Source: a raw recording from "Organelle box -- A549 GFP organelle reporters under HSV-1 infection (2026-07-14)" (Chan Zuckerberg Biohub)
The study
Live A549 human lung adenocarcinoma cells, each well carrying one GFP-tagged organelle marker, were left uninfected or infected with mCherry-tagged herpes simplex virus 1 (MOI 3) and imaged on a spinning-disk confocal every 3 h. The collection lets organelle reporters be compared with and without infection.

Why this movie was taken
It is one of 18 uninfected fields (wells A3, B3) for this marker, alongside 32 infected ones; it was not chosen for what it shows. Four panels of one field: top left, GFP, labelled ATG101 (autophagosome formation sites), but this name is doubtful: the archive's lines may have been swapped, and the marker may be EDC4 (P-bodies). Top right, label-free phase, one plane. Bottom left, the virus's mCherry channel, one plane; no virus was added here. Bottom right, Hoechst (DNA), one plane. Seven frames, 0 to 18 h after virus was added to the infected wells; 0.351 µm per pixel. GFP is a maximum projection that may not span the whole cell depth. Fluorescence is shown with gamma 0.7 and fixed contrast; the brightest parts can saturate. Bleaching, drift and focus are uncorrected, and cells can move, divide or detach unseen between frames.

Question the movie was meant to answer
Without virus, how do the GFP reporter's pattern, the cells and their nuclei look over 18 h, and does anything change?

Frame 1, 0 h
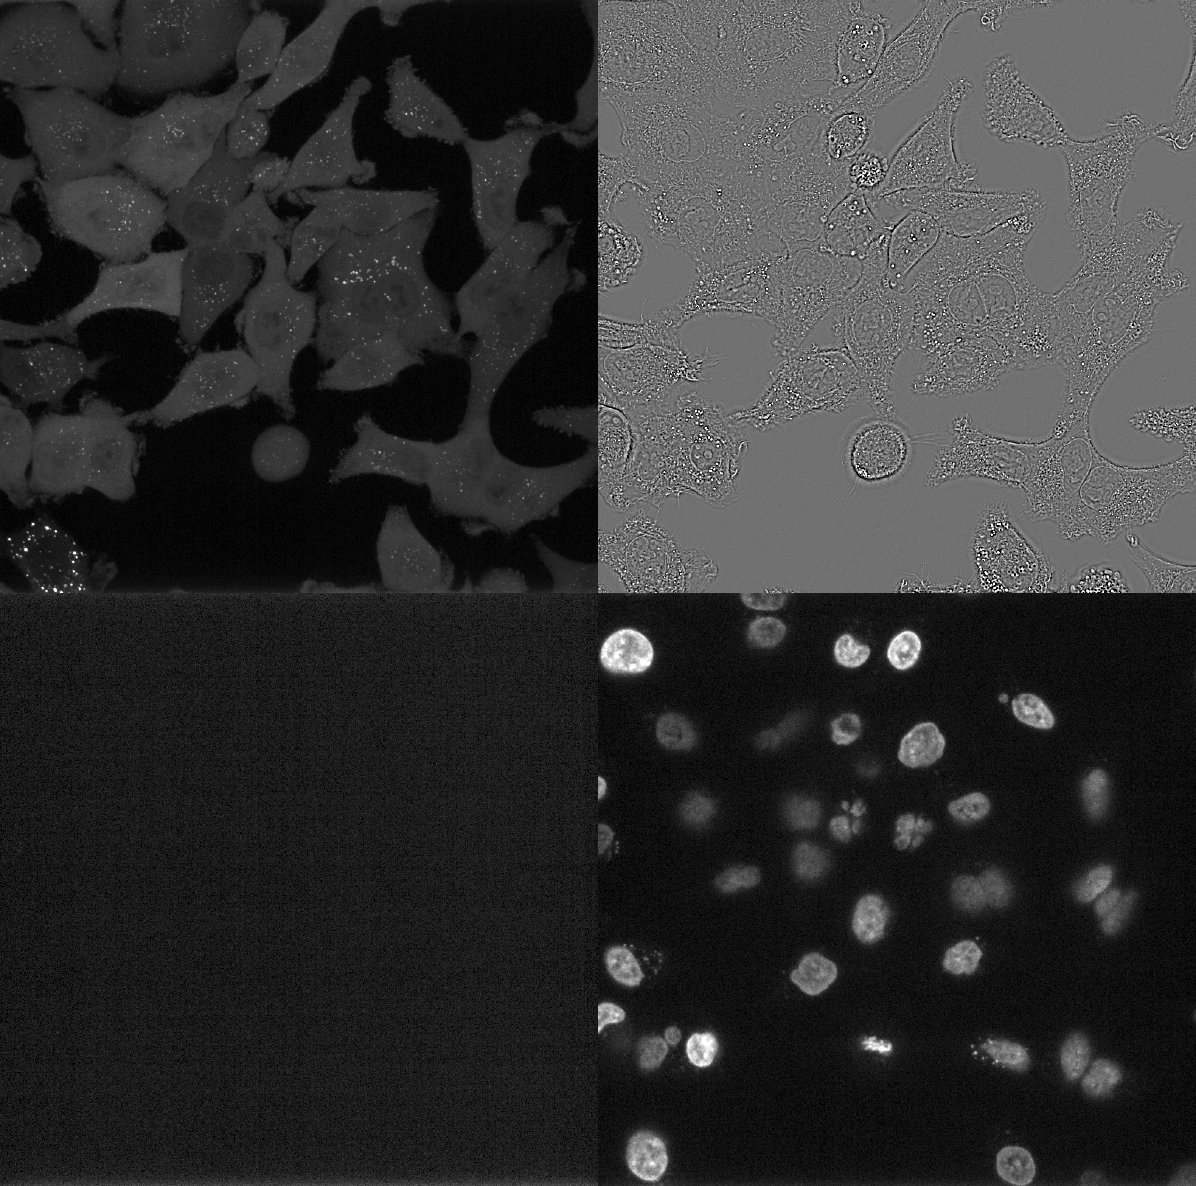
These A549 cells, an epithelial line from a lung adenocarcinoma, are growing uninfected as a patchy monolayer, giving the baseline against which HSV-1's effects on one GFP-tagged protein can be judged. The tag's identity is uncertain. ATG101 belongs to the ULK1 complex, which gathers at ER-associated sites to start autophagosomes, especially during starvation; EDC4 is a scaffold for mRNA decapping that concentrates in P-bodies. Either could give what most cells show: a dim cytoplasmic pool plus small discrete puncta, so the pattern alone does not settle the name.

Most cells are spread, with intact interphase nuclei. One rounded cell is in mitosis, its chromosomes condensed into a compact metaphase-like plate seen edge-on. It keeps about seven small, weak puncta but none of the bright ones that dot its interphase neighbours. In other cells P-bodies disassemble around mitotic entry [PMC3534667] and autophagosome initiation is repressed in mitosis [PMC7138195], so a partial loss would fit both candidates. Puncta number varies between neighbours. One cell near the field's edge carries much larger, brighter foci in a cytosol only about a third as bright as its neighbours', so more of its tagged protein seems to sit in assemblies; why is unknown.

The culture is not uniformly healthy: two nuclei in the central cluster are split into lobes, suggesting aberrant division or early apoptosis, a small round granular body beside them is probably a dying cell, and some cells have Hoechst-positive specks or small bodies beside the nucleus, possibly micronuclei or dye in lysosomes. The mCherry channel holds only background, as expected without virus.

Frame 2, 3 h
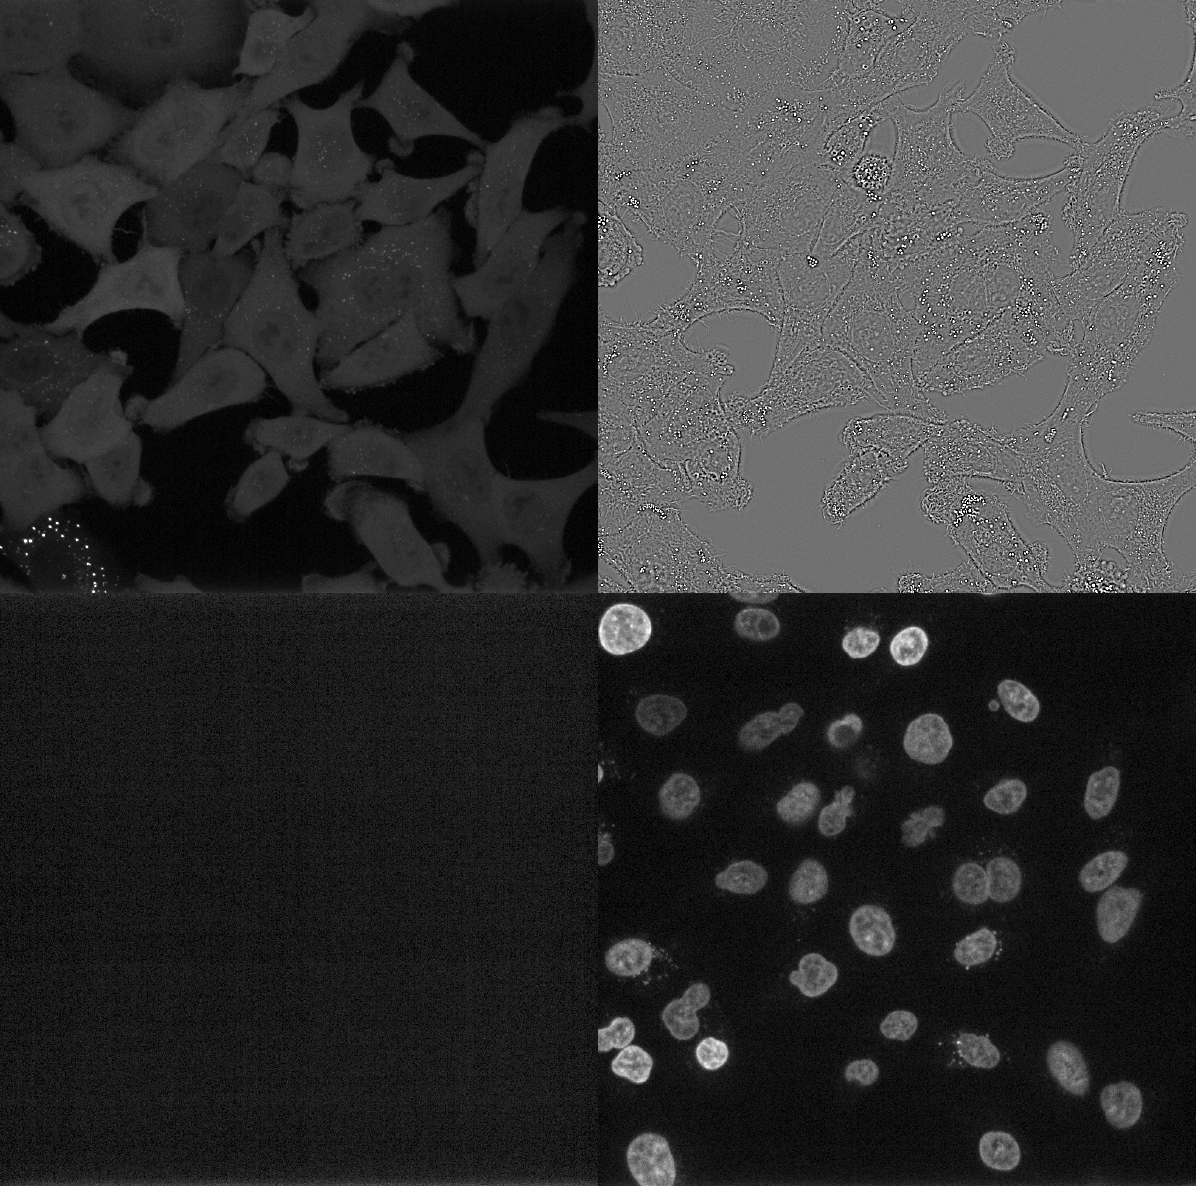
The mitotic cell has divided: two small daughters now lie side by side where it had rounded up, already flattening, with decondensed nuclei. Mitotic exit was thus completed within 3 h, so this cell could finish division under the imaging conditions.

Across most other cells the GFP puncta have become fewer and fainter, and the diffuse pool is somewhat dimmer. The cells may be relaxing from handling stress at the start, with P-bodies dissolving or autophagosome initiation slowing, depending on the tag. Bleaching or the focus shift that sharpened many nuclei could also contribute. The cell with large foci keeps them bright, so its assemblies are either more stable or simply bright enough to stay visible.

The two lobed nuclei persist, now looking smoother and more joined rather than condensing or fragmenting, which weakens my earlier suggestion of early apoptosis. Hoechst specks now surround more nuclei, probably dye in lysosomes. The mCherry channel remains background.

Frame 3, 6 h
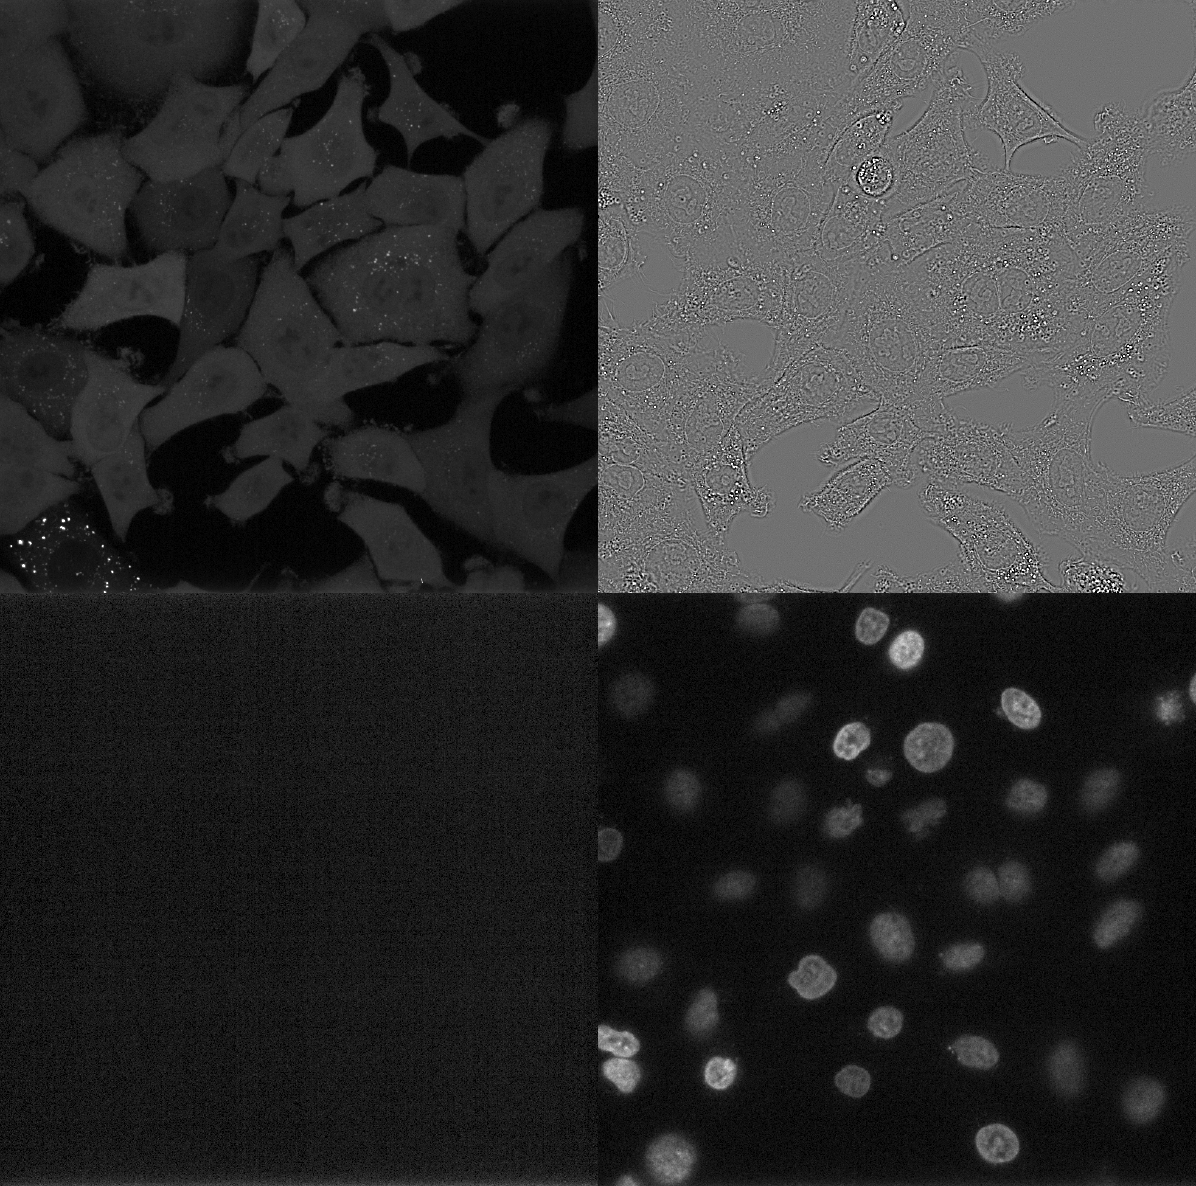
The GFP puncta recover only slightly: bright ones rise from about 1 to 2 per 1000 µm² of cell, against about 12 at 0 h. They are clearest in the large central cell, whose two abutting nuclei show it is binucleate, probably after an earlier failed cytokinesis or fusion. Assemblies of either candidate protein can form and dissolve within hours. Focal depth may help explain the small return, because many nuclei blur again and the perinuclear Hoechst specks are lost. It explains the earlier fall less well: nuclei are now about as blurred as at 0 h, yet bright puncta are only about a sixth as dense. A real loss after the start, such as relaxation from handling stress, therefore remains the better guess. The cell with large foci keeps them, rearranged around its nucleus, so its unusual state is lasting.

The cells remain motile, changing outline and spreading into some gaps without visible retraction of the monolayer. Among the central cells, a round, granular, vacuolated body contains a small Hoechst-positive remnant and little GFP; it is probably a dying cell or debris, already present at 0 h. No clear metaphase or anaphase is visible, and mCherry remains background.

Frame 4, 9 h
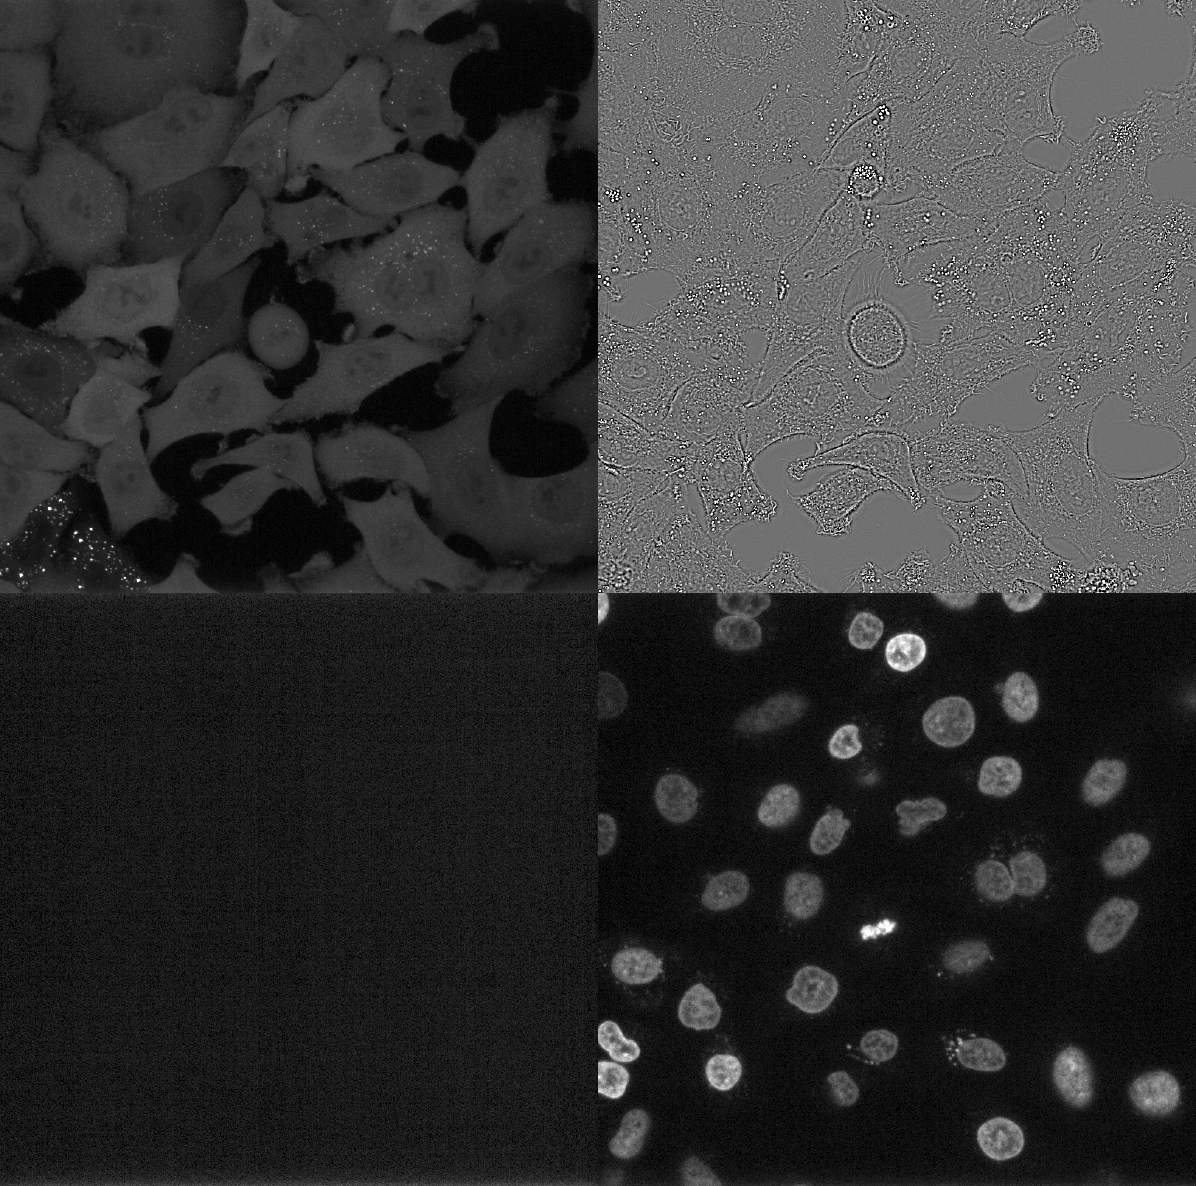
A central cell has entered mitosis since 6 h. Its large interphase nucleus has become a compact, edge-on, metaphase-like plate, and its body has rounded up, opening gaps beside its neighbours. Fine retraction fibres still radiate from it; in other cultured cells such fibres help position the spindle and guide respreading [PMC7614879]. Its GFP is mostly diffuse, but a few puncta remain, two of them bright, so mitosis has not cleared them fully.

The cell with large foci also appears to have divided in this interval. Its single large nucleus has become two smaller ones, one cut by the field's edge, and bright foci occupy two adjoining territories. No mitosis was caught, so arrival of a similar neighbour is possible, but inheritance of foci by both daughters is the simpler reading. The uninfected culture is therefore still cycling.

The diffuse pool has brightened by about a third, so bleaching alone cannot account for the earlier dimming. The binucleate cell keeps about as many puncta against this brighter cytosol. Nuclei sharpen and perinuclear Hoechst specks return without a fall in puncta density across the field, which weakens focus as a full explanation.

Of the two irregular central nuclei, one is still indented and the other nearly oval; neither is pyknotic, arguing further against apoptosis. The vacuolated body has shrunk and its Hoechst remnant has faded, consistent with a breaking-down corpse or a changed focal plane. mCherry stays at background.

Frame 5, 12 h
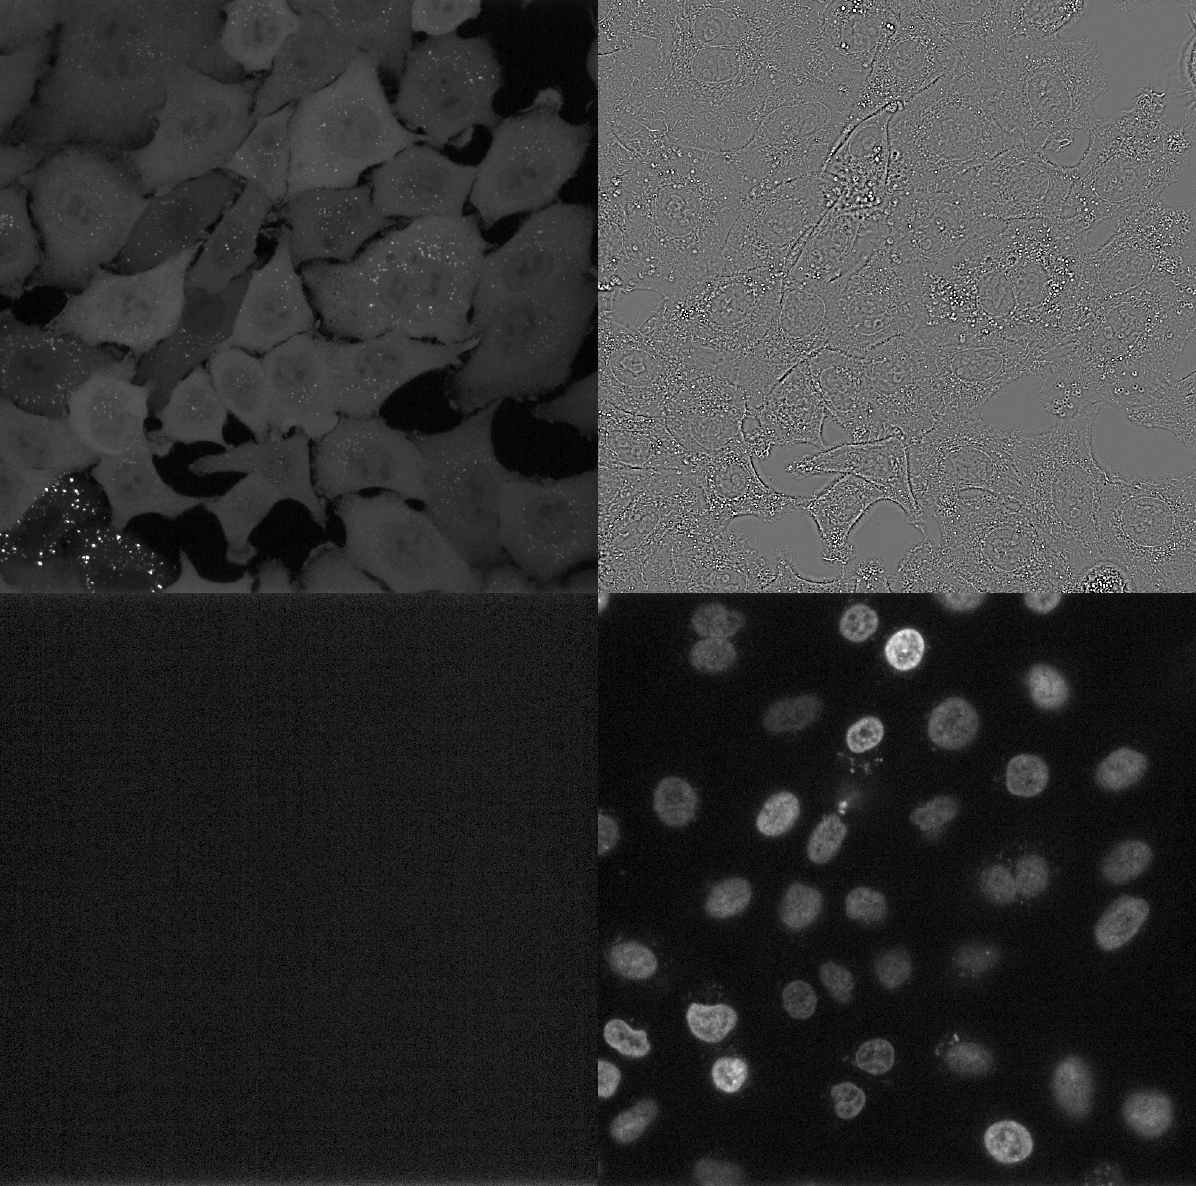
Two neighbouring cells have each completed division within this interval. Where the metaphase cell and the large interphase nucleus beside it lay at 9 h, four smaller, decondensed nuclei now sit in four flattened cells. The second cell apparently entered and left mitosis unseen between frames, though which daughters belong to which parent is partly inferred from position. Their respreading has filled the gap opened by rounding. GFP puncta are visible in some of these daughters. The metaphase cell had kept a few, so they may be carried through division, newly assembled, or both.

Puncta are also more conspicuous in the binucleate cell and many others while several nuclei blur, making focus a rival to real assembly, but their density is still only about a third of that at 0 h. The two cells with large foci, probable daughters of the original one, lie side by side and both keep bright foci as they spread.

The round vacuolated body has given way to a looser cluster of granules with bright Hoechst specks nearby, probably a corpse fragmenting or being engulfed by neighbours, although engulfment itself is not visible. mCherry remains background.

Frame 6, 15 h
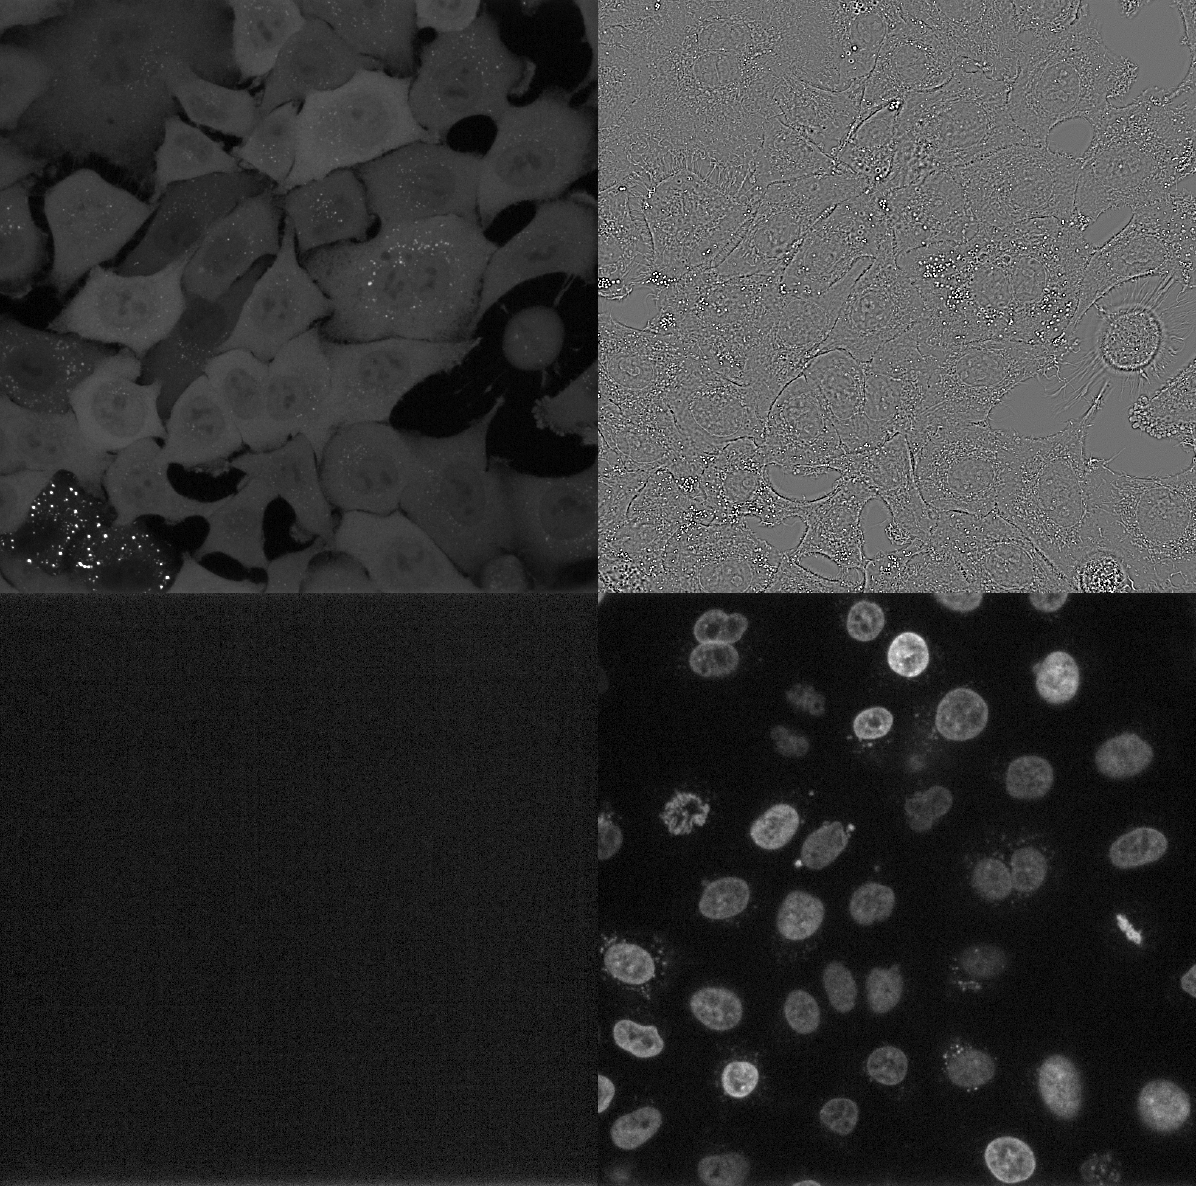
Three cells are now at different stages of mitosis or just past it, so the uninfected culture is cycling asynchronously and still dividing at 15 h. At the monolayer's right side, a broad, spread cell has rounded up with its chromosomes in an edge-on metaphase plate. It has left a wide gap spanned by retraction fibres, and its GFP is mostly diffuse with about three small puncta. On the left, another nucleus has condensed into separate chromatin threads, indicating late prophase or prometaphase, while its cell is still angular, only partly retracted from its neighbours and still holding several puncta. In the upper left, two small cells with dim, lumpy nuclei replace one interphase cell, probably daughters still re-forming their nuclei.

Bright puncta have become sparser across the field as nuclei sharpen, the pairing seen at 3 h though not at 9 h, so focus may contribute. The binucleate cell's remaining puncta cluster near one side of its nuclei. The two cells with large foci remain adjacent and both keep bright foci in a dim cytosol. The granular corpse has largely dispersed, leaving a few Hoechst specks; mCherry remains background.

